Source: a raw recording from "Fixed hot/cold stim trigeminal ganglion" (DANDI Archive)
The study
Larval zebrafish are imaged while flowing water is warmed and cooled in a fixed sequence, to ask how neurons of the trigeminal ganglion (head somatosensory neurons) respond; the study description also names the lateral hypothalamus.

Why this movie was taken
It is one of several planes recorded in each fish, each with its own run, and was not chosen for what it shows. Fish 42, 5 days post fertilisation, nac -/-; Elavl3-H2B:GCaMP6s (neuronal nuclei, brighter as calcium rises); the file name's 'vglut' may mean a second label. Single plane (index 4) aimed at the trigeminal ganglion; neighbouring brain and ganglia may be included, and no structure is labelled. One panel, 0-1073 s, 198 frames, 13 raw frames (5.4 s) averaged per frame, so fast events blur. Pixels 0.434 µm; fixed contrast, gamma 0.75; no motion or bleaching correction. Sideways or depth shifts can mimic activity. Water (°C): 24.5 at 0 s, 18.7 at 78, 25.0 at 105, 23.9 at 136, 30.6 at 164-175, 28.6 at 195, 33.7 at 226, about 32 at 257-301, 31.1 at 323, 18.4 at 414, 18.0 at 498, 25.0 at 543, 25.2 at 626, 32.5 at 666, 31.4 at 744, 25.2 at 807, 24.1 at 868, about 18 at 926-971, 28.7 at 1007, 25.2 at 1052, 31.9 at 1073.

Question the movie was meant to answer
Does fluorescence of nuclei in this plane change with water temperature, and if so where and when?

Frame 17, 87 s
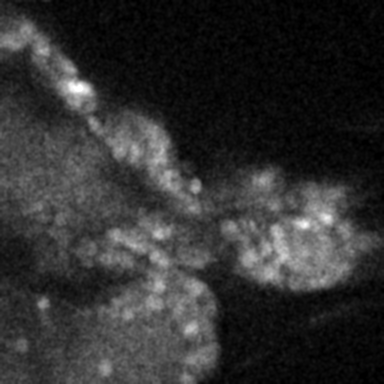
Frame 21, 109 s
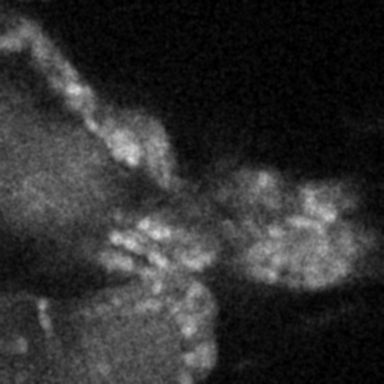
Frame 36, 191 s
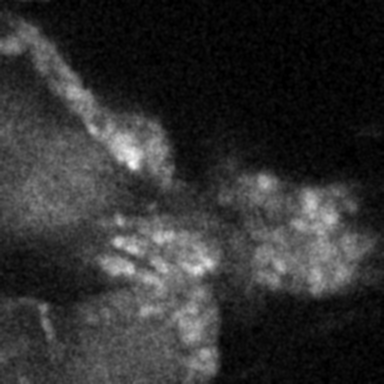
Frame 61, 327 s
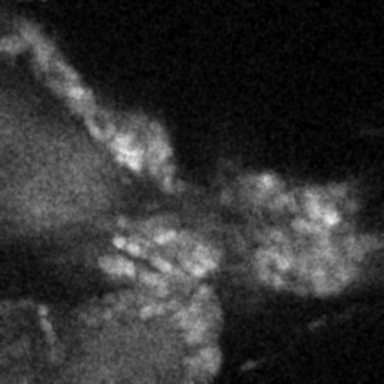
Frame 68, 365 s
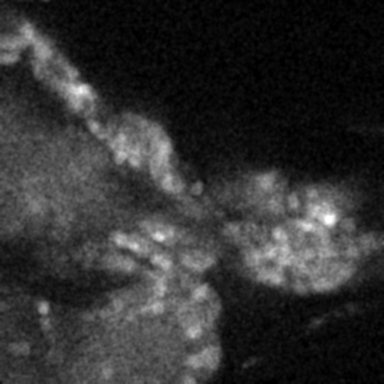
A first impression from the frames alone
A small pair of neurons brightens in all three coolings to about 18 °C, weakens during cold holds, and falls silent on rewarming. Seen: the site is near saturation at 71-76 s, saturates at 398-425 s and 915-948 s, fluctuates during both long holds (often one cell stays bright while its partner dims), and is at its neighbours' level by 534 and 997 s. At 833 s, in about 24.7 °C water and a comparable layer, it is only moderate. Cooling from 31.4 to 25.2 °C gives no clear response. Inference: firing needs cold below an approximate level as well as falling temperature, with a strong cooling component and a weaker sustained one. So few cells in an otherwise quiet chain suggests a sparse cold channel. Its brightness at 0 s in 24.5 °C water and the cooling-linked layer shift are the main cautions.

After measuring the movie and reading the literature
A few larval zebrafish ganglion neurons brighten in cold
In one young zebrafish, a tiny patch of neighbouring nerve cells beside the brain brightened in all three chillings of the water to about 18 °C, and the same spot did so in three other recordings of that fish, although tissue movement caused by the temperature change explains a large part of the brightening.

Not testable here: no static label, no volume, no ganglion marker, no behaviour record. One test that could be run, for a cooling-rate component, came out against the first reader.

In this movie a patch of two nuclei, with a third beside them, brightens in 3 of 3 coolings to about 18 °C. The partners can act separately: near 474-485 s one jumps to saturation while its neighbour stays dim and the layer changes little.

The chief hazard is movement in depth. The tissue slides to another layer on cooling, as a published study of cooled larvae also describes, and layer alone explains 77-79 % of the brightness of the two nuclei. Averaging and contrast cannot create the effect, but a single plane could. At matched layer the second nucleus is still .78 in cold against .50 in neutral water, while neighbours barely differ. A stricter control leaves a cold signal at 3 of 3 sites. About half of the raw rise is optical; the rest behaves like calcium activity.

The spot repeats in 3 of 3 other planes of this fish: .44 to .76, .31 to .47, .30 to .62, at a lower layer index in cold. I picked those sites from the later coolings, so the first cooling is a fair held-out test: 4 of 4 sites pass. This is one animal. In fish 83, 3 of 4 other cold-active nuclei survive layer control, but only 1 of 4 responds to the first cooling. Fish 60 shows 0 of 31, in a field without the chain.

What does the patch follow? At 24.9 °C it is no brighter during fast cooling than in near-steady water, and cooling rate adds almost nothing once cold and layer are included. So cold level matters; the 'strong cooling component' is not supported. I find no fixed threshold either, since two ramps through 20-22 °C give different brightness, and in one plane the first response peaks only as rewarming starts. Fading during the second hold occurs in 4 of 4 runs, but the layer drifts slightly too, so it is likely rather than proven. 'Silent on rewarming' cannot be separated from refocusing. The pair is sparse (2 of 37 chain nuclei pass a strict criterion) but not unique.

Best reading: sparse cold-activated neurons, probably sensory and possibly trigeminal; cause, channel and ganglion identity are untested. Such cells are established in mammals and this dataset was made to find them. The nearest paper opened, on cooled zebrafish larvae, reports a widespread brain surge, not sparse ganglion cells. Volumetric imaging with a static nuclear label and cooling steps of separate rate and end point would decide.

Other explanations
1. Layer shift alone: about 10 % as whole cause, near-certain as contributor (layer-only R2 .60-.89 at fish-42 sites). Against: matched-layer excess, held-out first cooling 4 of 4 at lower D, one independent event.
2. Direct effect of cold on indicator or calcium buffering: about 3 %. Against: neighbours at the same layer hardly change. For a small part: median partial r of chain nuclei is .10-.22 in fish 42, slightly above zero.
3. General cold-induced calcium surge (PMC8996001): about 5 % as whole cause. Against: only 2 of 37 nuclei exceed partial r .5 in this plane. The same small positive median is a caution.
4. Real activity secondary to cold (movement, flow, strain of the shifting tissue): about 20 %; untested. Against: a similar layer shift at 811-840 s gave little.
5. Hold decline is refocusing: likely a large part in hold 1; possible in hold 2, least so in the main movie and plane 2.
6. Not the trigeminal ganglion (another cranial ganglion or brain margin): about 30-35 %; no marker.
(1-5 may act together; the figures are judgements, not calculated.)

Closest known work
Nearest, opened: PMC8996001 (Leyden 2022), two-photon calcium imaging of cooled zebrafish larvae. Same: fluorescence rises on cooling, recovers on warming, and z-drift occurs with cooling. Differs: pretectum and hindbrain, cooling to 11 °C, widespread surge; passages read give no ganglion result. Left as new: sparse, spatially repeatable cold-activated nuclei in a cranial-ganglion field at about 18 °C, in one fish.
PMC12633415 (bioRxiv 2025), opened: single-cell GCaMP6s in larval zebrafish trigeminal neurons; chemicals and heat >37 °C; no cooling test in passages read.
PMC7468449 (review), opened: mammalian low-threshold (about 28 °C) and high-threshold (about 5 °C) cold fibres; same kind of cell.
PMC5106201 (Emery 2016), opened: mouse dorsal root ganglion GCaMP, separate cold and heat neurons; 0 °C stimulus.
PMC13121368, opened: zebrafish CaMPARI2; no cold imaging in passages read.
PMC9408333, abstract opening only: zebrafish gluk2 knockout; no imaging mentioned.

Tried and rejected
Raw cold-minus-hot maps as proof: layer shift makes strong contrasts. Separate cooling-rate component: adds at most .01 R2 in fish 42. My own threshold 'below about 21-22 °C': withdrawn, ramps disagree. First-hold decline as adaptation: confounded. Frame 1 as a 24.5 °C response: different layer. Fish 60 as a clean negative: different field and a field-wide transient near 240-280 s. Fish 83 as full replication: weakened, since 1 of 4 nuclei fails layer control (partial r .12, p .195) and 3 of 4 stay at or below neutral level in the first cooling. Same-cell identity across planes: plane spacing not recorded, so the repeats may be one cell or stacked cells.
PROCESSING: frame averaging (5.4 s), smoothing and fixed contrast cannot create a selective temperature-timed rise, but averaging blurs onset and adaptation, smoothing mixes A and B, the ceiling clips A, and a single plane lets depth motion mimic activity.

